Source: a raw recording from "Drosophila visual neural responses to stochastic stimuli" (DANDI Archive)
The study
The authors altered ion channel expression in single cell types of the fruit fly motion-detection circuit, to ask how the timing of excitatory and inhibitory inputs sets the speed tuning of motion detection. Mi1 is a medulla neuron that excites T4, the direction-selective cell for moving light edges.

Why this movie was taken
It is one of many recordings, across flies and channel manipulations, made to measure neural responses to visual stimuli. It was not chosen for what it shows and may be uneventful. A living female fly overexpresses the potassium channel slowpoke in Mi1. Mi1 neurons in the optic lobe carry GCaMP6f (brighter when calcium rises), imaged by two-photon microscopy at 930 nm. One grey panel, 195 frames, 0 to 59.69 s, about 0.31 s apart; each averages 4 raw frames, so faster changes are blurred. Times assume 13 Hz; the series header says 3 Hz, taken to be an error. The clip is raw frames 7241-8020 of 11576. Stimulus content and times are not stored; horizontal stripes or uniform flicker are probably stray light. Stored frames appear motion-corrected, which can leave black margins and jumps. Contrast is fixed, with 1 px smoothing and 2x enlargement; no bleaching correction. Scale is not recorded; orientation may be rotated or mirrored.

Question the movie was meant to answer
Does calcium in Mi1 neurons of this fly change over time during the visual-stimulus session, and if so where and with what time course?

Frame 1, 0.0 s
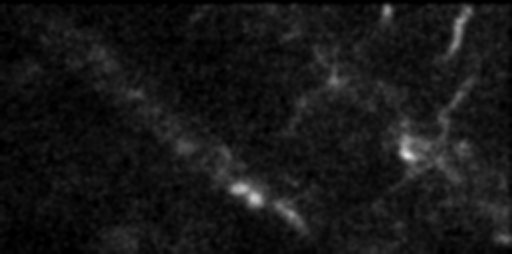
Mi1 neurons form part of the fly's ON pathway, with roughly one cell per medulla column. Each has a soma in the medulla cortex and a neurite that arborises mainly in layers M1 and M5 and ends in M9/M10. From other work, lamina neuron L1 supplies glutamate that inhibits Mi1, and GABAergic inhibition also contributes to the ON response (PMC6845231), so brightening relieves inhibition. Mi1 then depolarises in a graded way, calcium enters, and acetylcholine excites T4 dendrites in M10. Here Mi1 carries extra slowpoke, a potassium channel opened by calcium and depolarisation. This should speed repolarisation and perhaps shorten or weaken the calcium response, altering the timing of excitation reaching T4. The session probes how Mi1 calcium follows visual stimuli.

At this moment GCaMP6f is dim in most neurites. A faint oblique band of spaced swellings is probably a row of neighbouring columns' arbors in M1: faint out-of-focus bodies, perhaps Mi1 somata, lie on its outer side, and in other flies of this dataset Mi1 cell bodies border the outermost arbor row. Two adjacent varicosities and a short stretch beyond them are much brighter, as are a compact swelling among branching fibres and an isolated neurite segment, perhaps an axon heading deeper. A weak branch point with fine processes lies between these groups. The bright sites may hold more calcium, express more indicator or simply lie better in focus; one frame cannot separate these, so it serves as the reference, not proof of rest.

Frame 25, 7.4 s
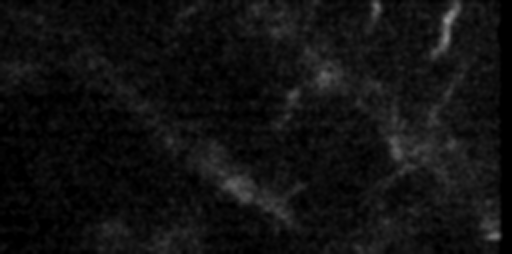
Mi1 calcium probably rises briefly and then falls across most arbors. By 1.2–1.5 s GCaMP6f brightens along the oblique band, at the compact swelling, in its neighbouring fibres and at the branch point. The band's end farthest from the paired varicosities has faded by about 3 s. Between the branch point and the swelling, arbor segments are clearest at about 2.5–3.4 s, so the two now look like parts of a second row, probably M5 if the band is M1.

The swelling dims at 2.5 s, recovers at 3.4–3.7 s, then fades. These unequal time courses would fit columns viewing different parts of a changing stimulus, with graded depolarisation opening calcium channels and extra slowpoke aiding repolarisation. Without stimulus times or a control, neither can be tested.

By 6.2–7.4 s the arbors are dim, yet the paired varicosities, the branch point and the fibres around the swelling are still recognisable, so defocus alone explains the loss poorly and a real calcium fall is likelier. The tissue also slides sideways, which may add some dimming. The isolated neurite stays bright until about 6.2 s, roughly a second longer than the arbors, before it fades too.

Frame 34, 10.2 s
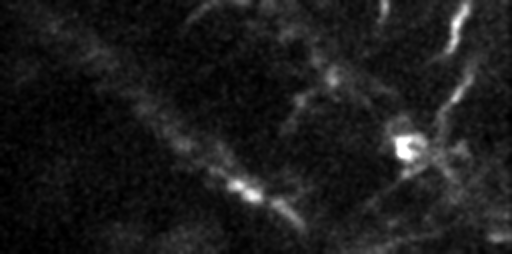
Mi1 neurites gain calcium steeply late in this interval. GCaMP6f stays low until about 9.2 s, then climbs within a second: the paired varicosities and swelling are clearly brighter by 9.8 s, and the swelling rises steeply again by 10.2 s. The fibre rising from near it brightens over the same steps; the isolated neurite does so mainly in the last.

The swelling's curl, its fibres and the paired varicosities are already recognisable before the rise, and these same outlines then brighten about two- to threefold, so refocusing explains little of it. The branch point changes far less, so a uniform brightness change cannot explain it either. Local calcium entry during graded depolarisation, stronger in some columns than others, fits best. The tissue slides back sideways by about 8 s without regaining brightness, which also supports reading the earlier dimming as mostly a calcium fall.

The swelling keeps a dim centre, perhaps an arbor curled around unlabelled processes. Extra slowpoke evidently does not abolish bright GCaMP6f signal, but its effect on kinetics cannot be judged here.

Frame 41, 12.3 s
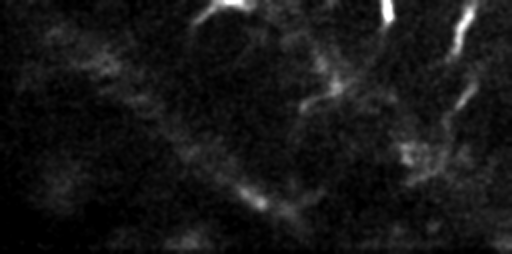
Mi1 calcium probably falls in the compact swelling over about a second, while other neurites hold or gain signal. The swelling stays bright until about 11.1 s, dims through 11.7 s and is faint by 12.0–12.3 s. Its curled outline and the neighbouring fibres remain recognisable at 11.7 s, so defocus alone explains this early loss poorly. A decline at this pace would fit calcium channel closure and calcium extrusion after repolarisation, filtered by GCaMP6f's own decay. Extra slowpoke could hasten it, but no control shows that.

The paired varicosities fade later, mainly after 11.7 s, whereas the branch point brightens by 11.7 s and the isolated neurite stays bright. A short neurite between them also brightens from 11.7 s, so Mi1 arbors do not follow one shared time course.

By 12.3 s the tissue has shifted and the swelling has lost its outline. An arched neurite at the edge of the imaged field starts brightening by 11.7–12.0 s, before that shift, perhaps through delayed calcium entry. Its further gain at 12.3 s comes largely from the displaced tissue carrying more of it into view.

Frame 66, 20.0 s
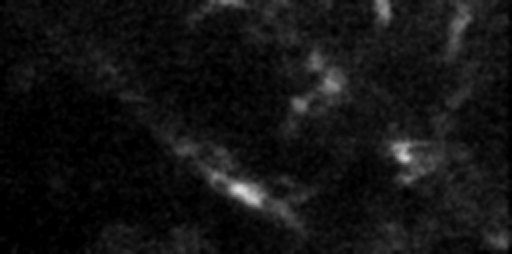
Mi1 arbors hold a low GCaMP6f signal for several seconds, then gain calcium between about 19.1 and 20.0 s. The arched neurite and both short bright neurites fade by 14.8 s. Their loss overlaps a displacement of the tissue, so only part of it can be read as calcium. From 14.8 to 18.8 s the paired varicosities and swelling flicker without a clear trend.

The paired varicosities start to climb by about 19.1 s and are much brighter by 19.7 s, when the swelling and branch point are legible and beginning to rise. By 20.0 s the swelling and the branch point's varicosities are brighter still. The branch point changed little in the rise near 10 s, so more arbors now take part. Graded depolarisation reaching many columns at once, as during a widespread brightening, could do this.

Movement contributes at the margins: the tissue is displaced again, which brings the arch back across the edge of the field, and the short neurites and the fibre near the swelling look blurred. The rise comes about 10 s after the last, perhaps a repeated stimulus, but two rises cannot establish a rhythm.

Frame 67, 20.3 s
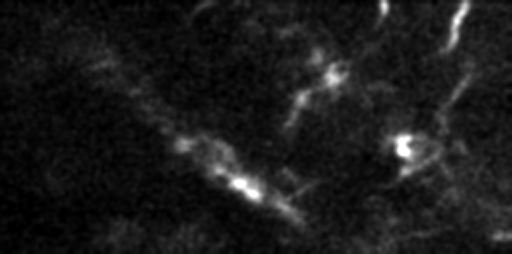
Mi1 arbors are still gaining calcium, although part of this 0.3 s step comes from tissue that was blurred at 20.0 s settling again. GCaMP6f brightens at the paired varicosities, the swelling, the branch point and the isolated neurite. Over the same step the varicosities separate into two sites, the isolated neurite narrows to a crisp line, and thin processes appear beside the band and around the swelling. Calcium entry could brighten these neurites but would not narrow them, so movement does contribute.

The arbors were legible at 19.7 s as well, however, and within those outlines the branch point and the swelling are now nearly twice as bright and the paired varicosities about a third brighter. Sharpening alone would not do that, so continued calcium entry through opened channels is the better explanation for most of the gain, and depolarisation reaching many columns remains the simplest reading.

The arch meanwhile dims because the tissue slides back and carries it across the edge of the imaged field, so it says little about depth or calcium.

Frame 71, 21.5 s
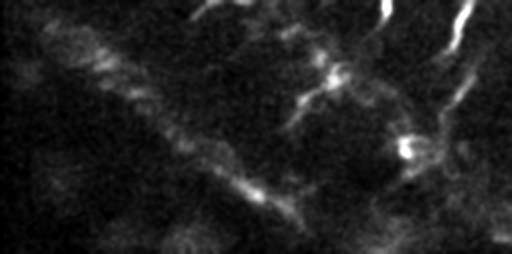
Mi1 calcium probably falls in the paired varicosities while it rises in arbors at the opposite end of the same row. GCaMP6f dips and blurs at the varicosities at 20.6 s, then recovers with their outline at 20.9 s, so that dip was movement. From 20.9 to 21.5 s they fade, although fine processes nearby remain resolved. Over the same steps the band's far end, faint at 20.9 s, brightens into several separate swellings.

This opposite change would fit columns viewing different parts of a stimulus, some repolarising as others depolarise. A tilting plane could also exchange the two ends. The arch and the short neurite also brighten now, with little sideways shift, about a second after the main arbors; they lagged in the same way near 12 s. That could be a delayed calcium rise, or another part of the tissue entering the plane.

The branch point stays bright, and the compact swelling shrinks only slightly by 21.5 s. A faint curved chain of processes now bridges them, supporting the earlier idea that both belong to a second row. The varicosities' decline could involve slowpoke-aided repolarisation, but this cannot be tested here.

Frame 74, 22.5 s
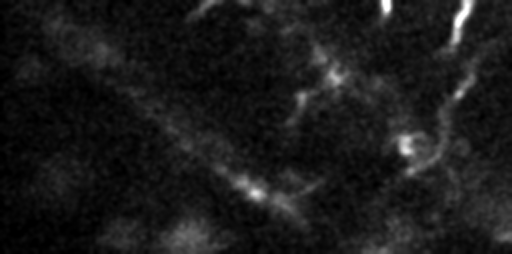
Mi1 calcium probably falls at the branch point and then in the compact swelling, while the paired varicosities lose little. The branch point loses GCaMP6f signal mainly by 21.8 s, when its outline also blurs, but at 22.5 s its fork is crisp again and still much dimmer than at 21.5 s. Refocusing without recovery favours a real decline. The swelling stays bright through 21.8 s and fades by 22.5 s with its curl still visible, so repolarisation may reach these two arbors at different times.

The band's far end loses about half its signal within 0.3 s and does not regain it. GCaMP6f can follow a fall of that speed: from the values given for a faster variant, its half-decay in other neurons is a few tenths of a second (PMC5138832). Brief calcium entry at the far end therefore remains a good reading of its flash at 21.5 s. The plane is probably still shifting a little: a side process appears beside the varicosities, and the fibre near the swelling becomes a continuous line. The isolated neurite stays bright, so the loss is not uniform.

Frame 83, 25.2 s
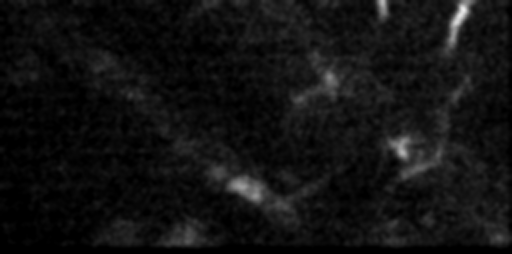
Mi1 calcium probably keeps falling at the branch point, while the briefer changes elsewhere come largely from the tissue moving through the imaged plane. Between 22.8 and 23.4 s GCaMP6f brightens slightly along the chain linking the branch point to the compact swelling, but fine processes appear there as well, so calcium entry and refocusing cannot be separated. At 24.0 s almost every arbor dims, and the paired varicosities recover within 0.3 s, which favours movement for that shared loss.

The swelling regains signal by 24.6 s, but as a forked outline rather than its curl. A different part of the arbor may now be in view, so its renewed brightness is weak evidence for depolarisation. The branch point's fork is readable at 24.6 s yet stays dimmer than at 22.5 s, as expected if its calcium channels have closed and calcium is being extruded; a small plane shift could contribute. The isolated neurite is still bright at 24.9 s, so it again outlasts the arbors, and no new shared rise begins here.

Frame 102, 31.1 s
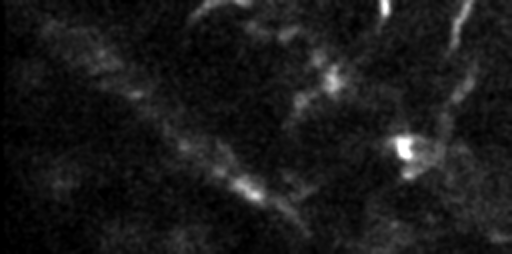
Mi1 arbors gain calcium together between 29.2 and 30.2 s, another well-supported rise. Movement blurs and dims them at 26.2–27.1 s, but by 28.3–29.2 s the branch point's fork, the swelling's curl and the paired varicosities are resolved again and still dim. GCaMP6f then brightens about twofold at the fork and the swelling, within these same outlines, and along the band toward its far end, so refocusing alone explains the gain poorly. Graded depolarisation across many columns, opening calcium channels, would fit.

After a brief dip at 30.8 s the swelling brightens further by 31.1 s while the branch point stays below its 30.5 s level, so columns may peak at different times. The tissue shifts slightly at that moment, making that last difference less secure.

Rises near 10, 20 and 30 s, and perhaps the one by 1.2 s, point to a stimulus repeated about every 10 s. In other recordings of this dataset, including a control fly whose tissue hardly moves, Mi1 signal also rises and falls with a period near 10 s, so rhythmic fly movement is an unlikely cause. Any slowpoke effect on timing stays untestable here.

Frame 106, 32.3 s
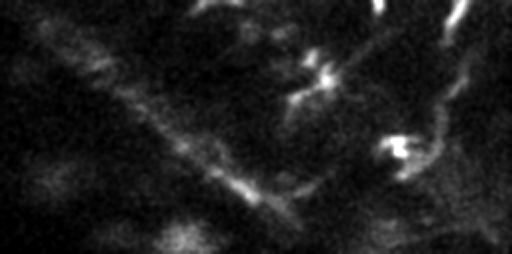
Mi1 arbors probably keep their calcium raised for about two seconds after the 30 s rise, longer at the branch point than along the band. GCaMP6f climbs at the branch point and its side varicosity from 31.1 to 31.7 s, softens with a brief blur at 32.0 s, and is bright again within a crisp fork at 32.3 s. The slip at 31.1 s was therefore probably movement, not an earlier peak. The compact swelling stays at the display's limit, so its own peak cannot be read.

The band beside the paired varicosities is brightest at 31.7 s; its inner swellings are dimmer by 32.3 s although fine processes are resolved. That may be local repolarisation, but the tissue is still moving: the fibre near the swelling becomes continuous, the isolated neurite thickens, and a diffuse patch brightens below the band.

A thin process now leaves the branch point toward the short bright neurite, perhaps one Mi1 cell's neurite linking its arbor to another layer. Persistent signal suggests continued calcium entry or slow indicator decay, despite extra slowpoke.

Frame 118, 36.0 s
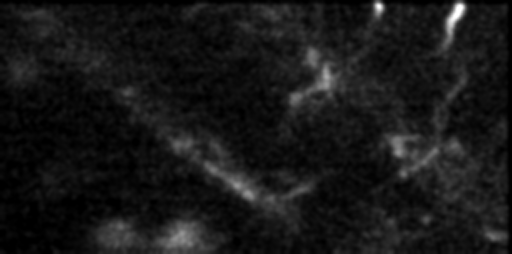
Mi1 calcium probably falls across several arbors, about four to five seconds after the 30 s rise. The compact swelling drops below the display limit between 33.5 and 34.8 s and is faint by 36.0 s, its forked outline still recognisable. The branch point dims and blurs at 34.2 s, recovers with its fork at 34.8 s, then fades within that outline. The momentary dip was therefore movement, while the later loss better fits repolarisation, with calcium channels closing and calcium being extruded. The paired varicosities and band also fade, mainly after 34.8 s, and the arch fades with them.

The isolated neurite and the diffuse bodies below the band, probably out-of-focus Mi1 somata, stay bright, arguing against a general loss of illumination. As after the earlier rises, the isolated neurite outlasts the arbors.

In other neurons GCaMP6f's half-decay is a few tenths of a second, judging from a faster variant's values (PMC5138832), so slow indicator decay, suggested at 32.3 s, is an unlikely main cause of the plateau; sustained calcium entry is likelier. Whether slowpoke shaped this decline cannot be judged without a control.

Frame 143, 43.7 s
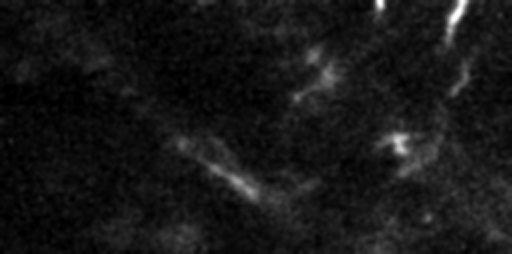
Mi1 arbors change calcium on different schedules here. From 36.3 to 37.2 s GCaMP6f falls further at nearly every site, including the isolated neurite; the frames are soft, but the signal stays low when outlines return, so much of this completes the decline after 34.8 s.

At 40.0 s the compact swelling doubles within one 0.3 s step and the paired varicosities gain moderately, while the branch point brightens only slightly. The swelling is back near its low level by 40.6 s with its outline still readable, which suggests a calcium pulse lasting well under a second, probably a short depolarisation in some columns. From 41.2 s the branch point climbs gradually, then jumps at 42.5 s with its side varicosity, the band and the isolated neurite, while the swelling is only moderate. By 43.7 s the branch point has faded within a crisp fork as the swelling rises and the isolated neurite holds. This exchange fits columns receiving different ON input, although the fibre near the swelling changes outline, so a tilting plane may contribute.

The 40 s rise keeps the roughly 10 s spacing, but it is brief and joined unequally, so the response differs from one cycle to the next. Its shortness may reflect the stimulus or slowpoke, which cannot be separated here.

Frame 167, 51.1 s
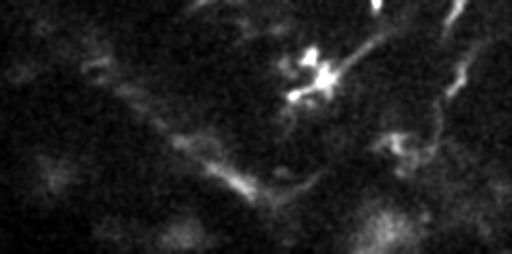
Mi1 calcium rises first in the compact swelling and the paired varicosities and then, more steeply, at the branch point. GCaMP6f strengthens at the branch point by 44.6–44.9 s as the swelling dims, continuing the earlier alternation. The arbors are weak by 45.8 s while the isolated neurite stays bright to about 46.2 s, so their loss is not a general dimming; the isolated neurite then fades and blurs by 47.4 s.

From 49.8 s the swelling and the fibre rising from it recover, the paired varicosities jump at 50.2 s, and the swelling peaks at 50.5 s while the branch point stays dim. By 50.8 s the swelling has dropped by about a third as the branch point nearly doubles, and by 51.1 s the branch point and its side varicosity reach the display limit with the band brighter toward its far end. Graded depolarisation reaching different columns about half a second apart would fit, as when a stimulus changes across the eye.

The outlines are shared before and after, but the process toward the short bright neurite reappears and a diffuse body below the swelling brightens, so a small plane shift may add to the gain. The timing again fits a roughly 10 s cycle, with arbors joining unequally.

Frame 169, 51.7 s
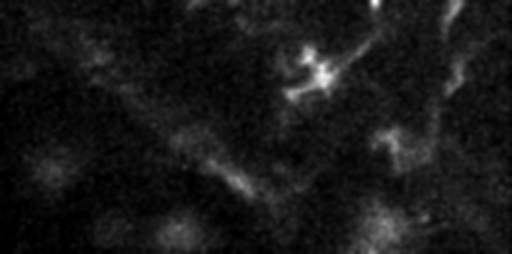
Mi1 calcium probably begins to fall at the branch point almost as soon as it peaks, before movement dims most of the field. Between 51.1 and 51.4 s GCaMP6f at the fork and its side varicosity drops below the display limit and the band weakens, while the compact swelling and isolated neurite hold or brighten slightly. Local repolarisation, with less calcium entry and continuing extrusion, would fit this difference. A slight plane shift could contribute, because a thin process below the fork blurs in the same step.

By 51.7 s the isolated neurite and the fibre near the swelling also fade, the swelling changes outline and the curved process beyond the band nearly disappears, so this later loss is mostly movement. The fork stays fairly bright, so calcium has probably not returned to its earlier low level.

The peak looks briefer than the plateau after 30 s, but refocusing may have exaggerated the 51.1 s brightness. Slowpoke is present throughout, so it alone cannot explain that difference.

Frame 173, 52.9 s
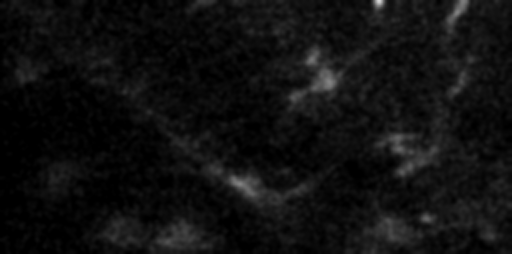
Mi1 calcium probably falls at the branch point about a second after its 51.1 s peak, but movement soon hides the rest of the decline. At 52.0 s the compact swelling, band and isolated neurite regain GCaMP6f signal, confirming that the 51.7 s dimming was mostly movement. The fork is still bright then, so the fall suggested at 51.4 s was at most partial.

By 52.3 s the fork and swelling lose about a third or more of their signal with their branches still readable, while the paired varicosities lose least. Repolarisation in some columns before others would fit. At 52.6 s every arbor blurs and fades together, which is movement. By 52.9 s outlines return in part, but the isolated neurite and the short bright neurite recover only partly, and the fork, the band and the diffuse bodies are all dim together. Refocusing is therefore incomplete, and the fork's dimness then cannot be taken as calcium loss; neither the decay rate nor any slowpoke contribution can be read.

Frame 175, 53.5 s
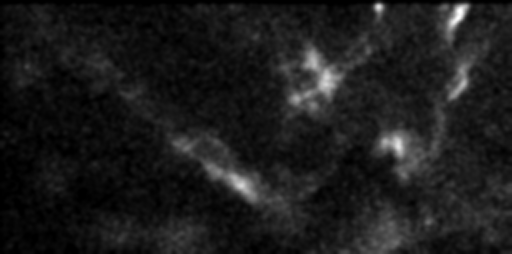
Mi1 arbors show no secure shared calcium rise here, because much of the GCaMP6f gain comes as tissue returns toward the imaged plane. At 53.2 s the branch point brightens and resolves into a crisp fork with its side varicosity and fine twigs, which calcium entry alone would not do, and nearly every site gains in the same step.

By 53.5 s the branch point roughly holds while the compact swelling brightens by nearly half again. A gain at one arbor but not its neighbour fits local depolarisation, with calcium channels opening in some columns. Its forked outline gives way to a curl, however, so another part of the arbor may be in view. The isolated neurite and the fibre near the swelling also brighten and broaden, a looped process stands out along the band, and the curved process beyond the paired varicosities fades. These mixed changes suggest that a shifting plane and unequal calcium entry both contribute, and these two steps cannot separate them.

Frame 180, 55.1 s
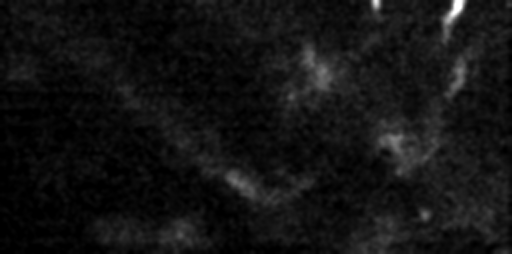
Mi1 arbors probably lose calcium together after 54.5 s, although movement blurs the end of the decline. At 53.8 s the compact swelling brightens to the display limit while the branch point dims slightly. The fibre beside the swelling sharpens in the same step, so refocusing accounts for some of that gain. From 53.8 to 54.5 s the swelling stays bright with little net change while fine processes remain resolved, so its calcium probably holds roughly steady. The fibre now runs continuously around to a bead beneath the swelling, suggesting one Mi1 neurite feeding its arbor.

By 54.8 s the swelling and paired varicosities lose more than a third of their signal and the branch point somewhat less, with readable outlines, which fits repolarisation across columns. By 55.1 s the fork and fibre also blur, so movement may add to the smaller further loss. The isolated neurite stays bright throughout, arguing against a general loss of illumination and again outlasting the arbors. Any slowpoke effect on this fall remains unreadable.

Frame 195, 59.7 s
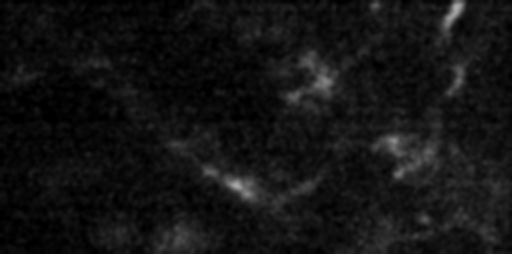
Mi1 arbors probably stay at low calcium through these last seconds, so the fall after 54.5 s was largely real. By 56.0 s the fork, its process toward the short bright neurite and the fibre at the compact swelling are crisp again, yet GCaMP6f at the swelling stays far below its 54 s level. Refocusing without recovery fits repolarisation with reduced calcium entry.

The paired varicosities brighten modestly at 56.6–57.2 s, soften at 58.2–59.1 s and sharpen again at 59.7 s. The process from the fork is clearest when they are soft, so alternating planes explain this better than calcium pulses. The isolated neurite dims after the arbors and the short one nearly vanishes, perhaps also through plane shift.

Mi1 calcium therefore changed during the session, unequally among arbors. This low stretch fits the second half of a roughly 10 s cycle, as after the earlier rises, but the recording ends before a rise near 60 s could be seen, and slowpoke's effect remains unresolved.

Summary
Mi1 neurons carry ON signals through the medulla. From other work, brightening relieves glutamatergic inhibition from L1, with GABAergic inhibition also involved (PMC6845231), so Mi1 depolarises in a graded way, calcium enters and acetylcholine excites T4. Extra slowpoke should speed repolarisation.

Here the Mi1 arbors gained and lost calcium repeatedly, while the tissue drifted through the imaged plane. Rises began near 10, 20, 30, 40 and 50 s, with an earlier one near 1 s. Near 10, 20 and 30 s and at 51.1 s the same outlines brightened roughly two- to fourfold at the responding sites, so refocusing explains little. Arbors usually stayed raised for about two to six seconds and were low in the second half of each cycle; at 40.0 s the swelling's pulse lasted well under a second. Sites differed: near 10 s the branch point barely joined, and near 50 s the swelling peaked about half a second before it. Brief shared dips such as 24.0 and 52.6 s were mostly movement.

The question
Yes: calcium in Mi1 very probably changes over time, at the branch point, compact swelling, oblique band (probably M1, with the second row M5) and the neurites running deeper, but unequally. Rises take about a second or less and recur about every 10 s. Other flies in the dataset, including a control whose tissue hardly moves, show a similar period, so a repeated stimulus is much likelier than rhythmic movement, perhaps alternating blocks of about five seconds. Stimulus times are not stored, so that drive is inferred. One manipulated fly beside one control cannot reveal slowpoke's effect.

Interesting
1. The branch point and swelling brighten out of step (40.0–44.9 s, and 50.2–51.1 s). They probably lie in the same row, so their columns may view different parts of the stimulus. Confidence is moderate, because a tilting plane could mimic some of this. Volumetric imaging with a calcium-insensitive red marker and receptive-field mapping would test it.

2. Calcium stays raised for about four to five seconds after 30 s despite extra slowpoke. In other work Mi1 calcium responses include a sustained component (PMC6845231), and the control fly here also shows elevations of about five seconds, so slowpoke at least does not abolish sustained responses. Confidence is high that the elevation is real, low about any slowpoke effect on its size or decay. Light steps of varied length in many control and manipulated flies would test it.

3. The isolated neurite rises two- to threefold in most cycles, as much as the arbors, but falls later by roughly half a second to several seconds (for example 6, 25 and 46 s). If it is an axon heading for M9/M10, slower calcium clearance there, or a cell with different input, could explain this. Confidence is moderate in the lag, low about its cause. Single-cell labelling with ratiometric imaging along one Mi1 would test it.

